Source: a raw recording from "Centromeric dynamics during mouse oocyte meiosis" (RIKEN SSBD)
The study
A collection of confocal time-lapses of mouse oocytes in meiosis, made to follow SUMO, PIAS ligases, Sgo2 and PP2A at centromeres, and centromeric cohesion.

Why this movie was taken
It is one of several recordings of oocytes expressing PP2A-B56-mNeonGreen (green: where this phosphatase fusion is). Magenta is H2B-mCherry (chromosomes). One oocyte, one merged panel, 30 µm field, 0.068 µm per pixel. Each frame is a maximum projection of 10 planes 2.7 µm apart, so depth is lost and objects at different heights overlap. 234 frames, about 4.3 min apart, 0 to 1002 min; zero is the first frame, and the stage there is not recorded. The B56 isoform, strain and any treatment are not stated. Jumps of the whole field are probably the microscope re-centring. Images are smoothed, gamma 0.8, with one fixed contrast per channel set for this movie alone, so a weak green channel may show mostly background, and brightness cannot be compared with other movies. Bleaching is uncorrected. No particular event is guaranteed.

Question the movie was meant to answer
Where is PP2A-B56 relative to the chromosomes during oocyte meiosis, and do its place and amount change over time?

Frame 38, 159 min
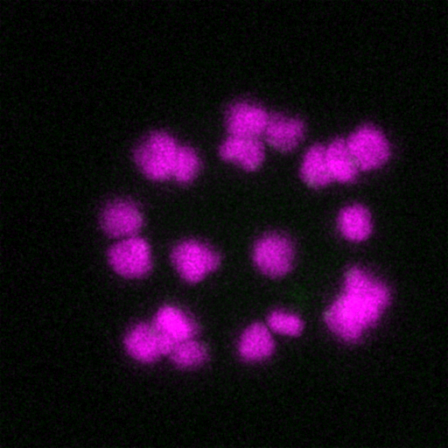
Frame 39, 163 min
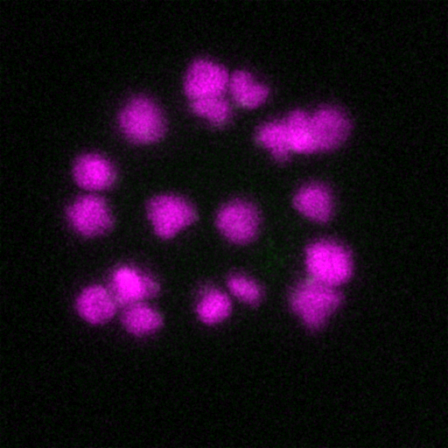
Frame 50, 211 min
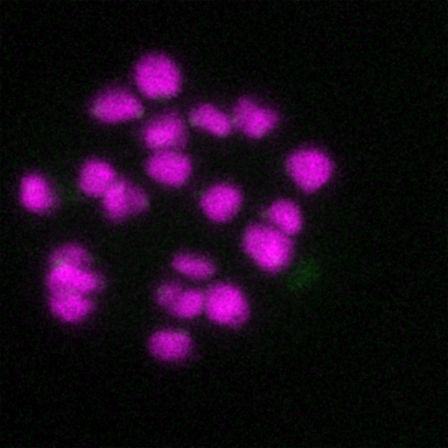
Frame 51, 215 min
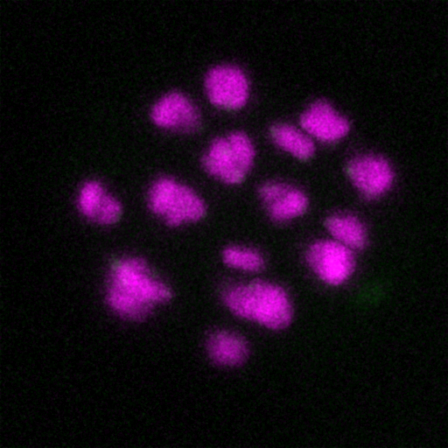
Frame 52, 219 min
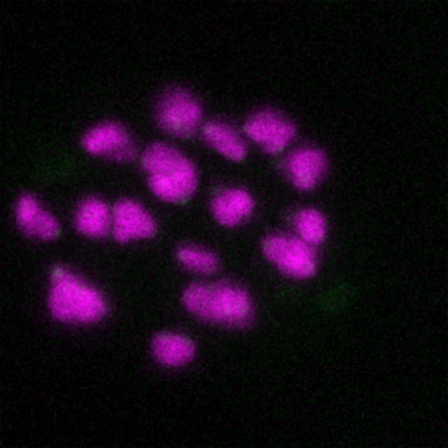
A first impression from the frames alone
Pole-like B56 patches appear one-sided before the bivalents align, then on both sides, and separate as congression begins. Seen: a soft patch recurs from about 159 min, with a fainter hint of signal below the set around 129 min. It lies outside the set after about 194 min and gains a fainter partner opposite by 202-211 min. By 245-254 min the patches are 26-28 µm apart, two on one side and one on the other, while bivalents taper toward them. Established: mouse oocytes lack centrosomes and gather several acentriolar MTOCs into poles. Inference: B56 may mark MTOC or pole material, with unequal pole maturation before bipolarity. The timing makes unrelated autofluorescence less likely. This site is separate from the centromeric pool.

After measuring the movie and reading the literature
Phosphatase B56 fusion at likely spindle poles
In two of three usable live mouse eggs in their first meiotic division, a tagged phosphatase subunit (B56) formed faint patches off the chromosomes that ended up on opposite sides like spindle poles; the third egg showed mainly one side, and no pole marker was imaged.

The first reader saw faint green patches beside the bivalents in a mouse oocyte expressing PP2A-B56-mNeonGreen, first on one side and later on both, and suggested pole material.

What cannot be tested comes first: no MTOC marker, tubulin, fusion-free control or z-stack is available. Pole identity is inferred.

The patches are there. With the green channel raised they are plain, and unlike chromatin they carry little H2B signal. In the main movie a dominant patch lies among the bivalents at 159-176 min and outside the set by 189-202 min; a weaker partner is clear opposite it at 206 min. As the bivalents form a belt, the sides move from 17-18 to 28 µm apart and then stay mostly at 26-27, nearly perpendicular to the belt.

Opposed patches were measured in 2 of 3 usable oocytes. L13 has them in 19 of 29 frames, separating to about 26 µm. L9 is weaker: 12 of 62 frames positive, 11 on the same side, never both sides together, with an opposite patch only faint by eye. L5 lost its cell.

In meiosis II the detector finds 0 of 117 frames in the main movie, 1 of 99 in L13 and 1 of 89 in L9. This argues against standing autofluorescence, and also against a constitutive MTOC label. It has no positive control, and L9's negative is weak because its sensitivity in meiosis I was low.

Two parts of the reader's account need softening. Small foci already flank the chromosomes on both sides at about 55-100 min, so the order is scattered foci, one dominant patch, then two poles. And the movies are maximum projections: a pole above or below chromatin is hidden, and tilt of the spindle axis could itself produce both the one-sided stage and some of the apparent separation. In L13 the first patch lies near the centre of the set, as tilt predicts. Projection could not, however, create green signal without H2B at opposed sites. That separation drives or accompanies congression causally is untested; both change with time.

The best explanation is B56 on acentriolar MTOC or pole material. Transiently asymmetric spindles are already known in control oocytes. The nearest paper opened shows B56-gamma at meiosis I poles and then the central spindle in C. elegans oocytes; in mouse oocytes PLK1 occupies poles, kinetochores and then midzone, and this fusion shows a midzone band at frames 90-92. What I did not find in print is B56 at mouse oocyte poles. The probable source paper was not readable. So this is a new case of a known kind; co-imaging with CEP192 or pericentrin in both divisions, with a fluorescent-protein-only control, would settle it.

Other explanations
1. Pole-region cytoplasm or minus-end-associated B56, not the MTOC itself: about 25%, contained within the pole explanation's 80%. For: arcs later, absence in MII. Against: compact foci at 55-100 min.

2. Fluorescent-tag or over-expression-driven recruitment to poles: about 10%, would need the untested control.

3. Autofluorescence, aggregate or lysosome: about 7%. For: no control, L9 mainly one-sided. Against: opposed geometry in 2 of 3 oocytes, timing, rarity in MII.

4. H2B bleed-through or out-of-focus chromosome: under 3%. Patches carry little magenta, though dR reaches 7-10 where they pass chromatin in f43-45.

5. For one-sidedness and the growing distance only: projection. The other pole may lie over chromatin or outside the 10-plane stack, and an axis tilting into the image plane would itself lengthen the projected distance. About 55%. In L13 the first patch sits near the centre of the set (2.1-2.7 µm), as this predicts.

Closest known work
Nearest: PMC7787666 (opened), C. elegans oocytes: PP2A scaffold PAA-1 and B56-gamma PPTR-2 at spindle poles in meiosis I, then central spindle; poles keep PP2A without B56. Same: B56 at poles of oocyte spindles, then midzone. Differs: worm, not mouse. Left as new: apparent B56 pole patches in mouse oocytes, with their course in meiosis I and non-detection in MII.

PMC4319955 (opened): EGFP-PLK1 in mouse oocytes at MTOCs/poles and kinetochores, then midzone. Same places and order; a kinase, not this phosphatase.

PMC4501430 (opened): CEP192-marked MTOCs fragment and merge into two poles; asymmetric spindles transiently in controls. One-sided-then-two-sided poles are therefore known; no PP2A match found.

PMC6063951 (opened): MTOC and tubulin asymmetry between spindle halves in mouse oocytes; no PP2A match in the passages returned.

PMC7072534 (opened): review of PP2A-B56 in mouse oocytes; passages returned discuss centromere and kinetochore pools, no pole pool.

PMC6398977 (opened): B56 isoforms at centromere v kinetochore; no match for spindle pole or centrosome.

PMC11291024 (opened): PP2A in Peromyscus oocytes; no relevant passage. PMC12436617 (opened): used for the citation.

PMC5432312 (not opened): B55-alpha in mouse oocytes, a different subunit. From memory, untested: CIP2A as a CEP192-linked MTOC scaffold in mouse oocytes.

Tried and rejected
Unmasked detection, meant to find a pole hidden over chromatin, was swamped by centromere puncta in the main movie, so one-sidedness there remains unresolved; it did find an L13 patch near the centre at f50-52. L9 never gave two sides in one frame, so no separation could be measured. L13 separation and belt elongation correlate only moderately (0.52), and the main movie's 0.87 is confounded by time. L5 unusable. Brightness was not compared between movies (per-movie scaling), and grey levels carry gamma 0.8. The MII negative lacks a positive control: no MII pole is known to be in view, end-on spindles could hide poles, and the search excluded anything within 6 µm of the centroid.

